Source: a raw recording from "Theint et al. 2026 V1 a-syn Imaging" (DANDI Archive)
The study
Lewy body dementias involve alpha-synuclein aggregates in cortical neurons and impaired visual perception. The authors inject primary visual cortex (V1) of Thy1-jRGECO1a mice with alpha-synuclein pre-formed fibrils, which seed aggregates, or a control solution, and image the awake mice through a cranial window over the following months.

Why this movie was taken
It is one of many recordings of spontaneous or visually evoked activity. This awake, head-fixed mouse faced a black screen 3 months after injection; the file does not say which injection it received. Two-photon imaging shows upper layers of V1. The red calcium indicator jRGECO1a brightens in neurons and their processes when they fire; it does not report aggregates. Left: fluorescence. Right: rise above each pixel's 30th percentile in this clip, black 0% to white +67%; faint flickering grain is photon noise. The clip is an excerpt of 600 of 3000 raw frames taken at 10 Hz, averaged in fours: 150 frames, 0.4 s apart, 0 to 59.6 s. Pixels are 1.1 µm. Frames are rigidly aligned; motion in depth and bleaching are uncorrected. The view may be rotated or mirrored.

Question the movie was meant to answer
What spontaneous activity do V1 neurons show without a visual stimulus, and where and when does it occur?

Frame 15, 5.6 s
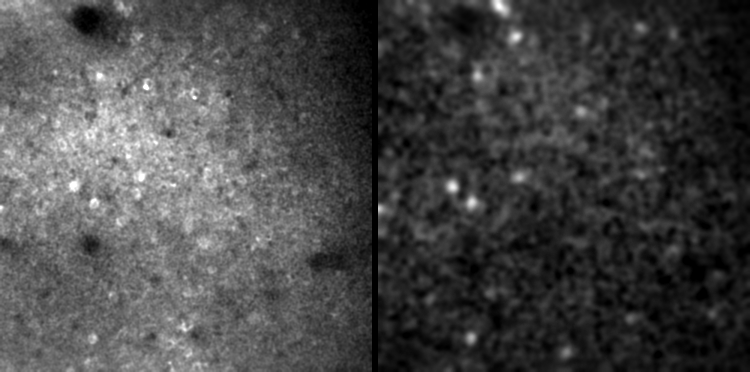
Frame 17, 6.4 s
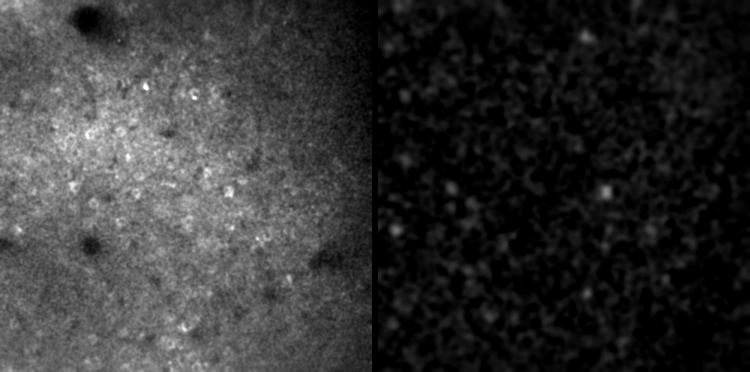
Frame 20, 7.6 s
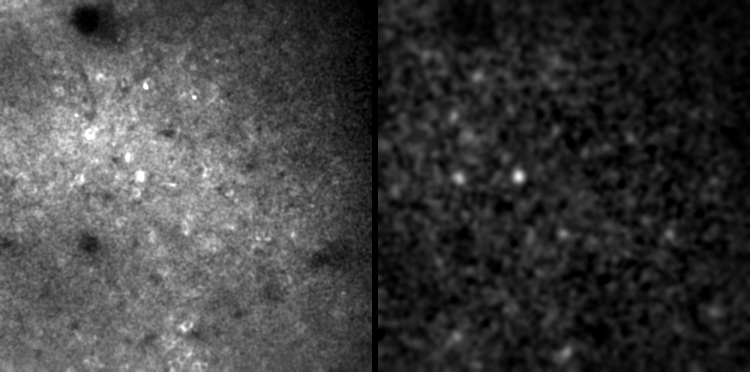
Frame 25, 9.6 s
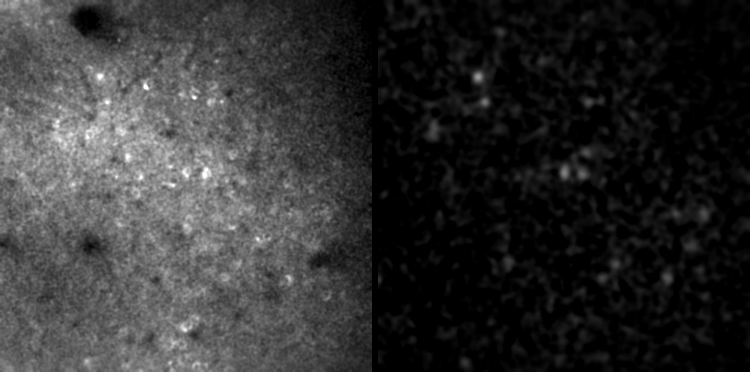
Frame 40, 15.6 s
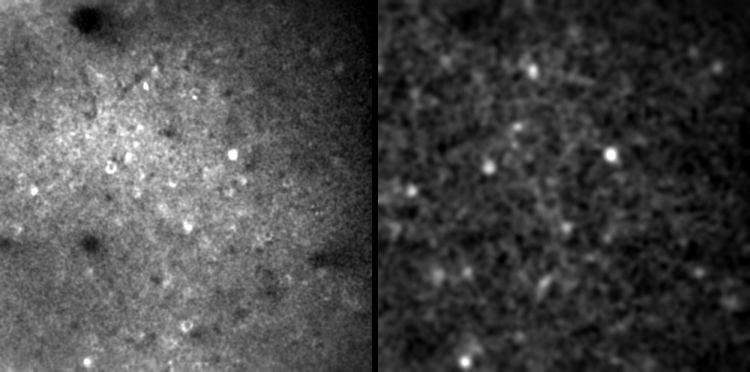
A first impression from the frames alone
A 'chorister' neuron recruited into shared episodes throughout the minute. The notes follow this neuron at 0.8, 2.4, 4.8 to 5.6 and 7.6 s and then drop it. A response at the same position appears again at 8.4, 23.6, 26.0 (elongated), 36.8, 47.6 and, faintly, 54.0 s, mostly with raised neuropil or several other active cells. Leadership otherwise changes from episode to episode, so one cell that keeps returning suggests stable, uneven coupling to the population rather than random recruitment. It is not evident at 15.6 or 32.0 s, two episodes with tissue displacement, so it may have left focus then. Hub-like or strongly population-coupled cells are known; whether this cell drives or only follows the population is unknown.

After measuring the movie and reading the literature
One neuron mildly tied to shared bursts
One nerve cell in a mouse's visual cortex lit up about a dozen times in a minute, on average when more of its neighbours were active than usual, but only 4 of its 12 flashes began in the busiest moments and it was not seen in 5 of the 12 largest bursts.

Two tests the claim most needs cannot be run here: stability over the full recording, and onset order at 10 Hz. After correction for having picked this cell from 335 sources, its coupling is not exceptional (p 0.95 over the minute, 0.51 in the first 10 s).

The cell is real. A soma-sized source near the middle of the bright tissue rises at all the times listed, always within a few pixels of one spot. The 54.0 s response is faint, and the elongated one at 26.0 s probably includes a second source. The reader missed firing at 14.4, 30.0, 43.2 and 46.0 s; three of these came when the field was no more active than usual.

Is it a chorister? Mildly coupled, yes. Its 12 onsets fall at above-average co-activity (p 0.007), and 10 of 19 active frames are in the busiest fifth, against 3.9 expected. But only 4 of 12 onsets start there, which chance could give (p 0.20). Spots without a cell show no such coupling, so local neuropil bleed is not the cause. It ranks 32nd of 335 over the minute, first in the opening 10 s and 107th after that. Of the twelve largest episodes it was active in five, below threshold in two and not active in five.

Some measurements favour stronger coupling. Milder neuropil subtraction makes it significant throughout, though that inflates all cells. Stricter cell lists rank it 6th of 213 or 2nd of 152. Late onsets alone still favour co-active moments (p 0.04). The reader's suggestion that it left focus also has support: with active cells masked, the tissue pattern is unusual at four of its five absences, and dropping displaced frames lifts it to second of 335. That filter mainly removes large episodes and was chosen after seeing the data. The fifth absence, at 52.0 s, and a weak response at 19.6 s occurred in acceptable focus.

So a mildly coupled, ordinary cell is likeliest (about 65%); a strongly coupled cell partly hidden by movement remains possible (about 25%). Driving or following is untested. Averaging to 0.4 s merges nearby firings and inflates apparent coincidence, the one-minute excerpt and early choice favour a chance leader, and uncorrected depth motion affects both the cell and the co-activity count.

The nearest paper, PMC6557841, already describes a continuous soloist-to-chorister range in awake mouse V1 with this method; nothing new remains. Five of five other movies show uneven, partly persistent coupling, though this cell could not be followed. The source paper could not be read. One cell, injection unknown, says nothing about alpha-synuclein.

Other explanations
1. A stable, strongly coupled cell hidden at times by tissue displacement. About 25%. FOR: similarity of static structure (active pixels masked) around the cell is in the lowest 0-14% at 15.6-17.6, 32.0, 33.6-34.0 and 59.2 s, covering 4 of its 5 absences. Dropping the worst 15% of frames raises it to rank 2 of 335 overall and 8 after 10 s (r 0.28, p 0.02). AGAINST: co-activity and similarity correlate (-0.46), so the filter discards mainly large episodes; it was chosen after seeing the data; the 52.0 s absence and weak 19.6 s response are in acceptable focus; and the cell was visible at 23.6 s, a frame flagged as displaced by the unmasked measure.
2. Pure chance plus selection. About 8%. FOR: selection-corrected p 0.51-0.95; in the first 10 s its 4 onsets are not significant (p 0.21). AGAINST: uncorrected whole-minute p 0.007-0.02.
3. Neuropil contamination or overlapping cells. Under 5% for the main events; likely contributes at 26.0-26.8 s. AGAINST: fixed, soma-sized source and null non-cell spots.
4. A hub that drives the population. Untested. Regressing out field-wide neuropil leaves -0.08 over the minute, but 0.36-0.37 (rank 18 of 335) in the first 10 s; the regression is over-strict because neuropil is itself population activity.

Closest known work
Nearest: PMC6557841 (opened passages): awake mouse V1 layer 2/3, two-photon, spontaneous activity; pyramidal cells span a broad, continuous range from 'soloists' to 'choristers' (497 active of 530 ROIs in 18 fields). Same area, method, state and phenomenon; differs in indicator and pairwise measure. Nothing is left as new beyond one more example cell.
PMC13171287 (opened passages): macaque V1/V4; coupling is a continuum, and some cells change coupling with condition. Differs in species and method.
PMC6458908 (opened passages): mouse cortex; coupling strength differs between fast and infraslow timescales, infraslow firing largely set by arousal.
PMC8376248 (opened passages): mouse visual cortex ensembles, stable and transient, with better-connected core cells; days to weeks.
PMC7224697 (opened passages): population coupling measured from two-photon data of awake mouse visual cortex.
PMC8643497 (opened passages): fibril-seeded mice, somatosensory cortex; pairwise correlation raised during whisking, not at rest. No single-cell claim.
Okun et al. 2015 (PMC4449271) could not be opened; known through the papers above.

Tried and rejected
- Same cell in the mouse's other two recordings: field could not be matched.
- Lead/lag: correlation is highest at lags of 0 and -1 frame (0.21, 0.19), but 0.4 s averaging makes direction unreadable.
- No neuropil subtraction: every cell follows the field (target r 0.60, rank 122 of 335).
- Excluding displaced frames: strengthens coupling but biased, because large episodes are discarded.
- Unmasked similarity replaced by a masked one.
- A switch from tight to loose coupling at about 9 s: dropped, because the early coupling is not exceptional after correction for selection (p 0.51).
- Positive control: a synthetic cell with 7 events placed in busy, in-focus frames after 10 s was detected about 78% of the time, false positives 8%, so a weaker coupling could be missed.

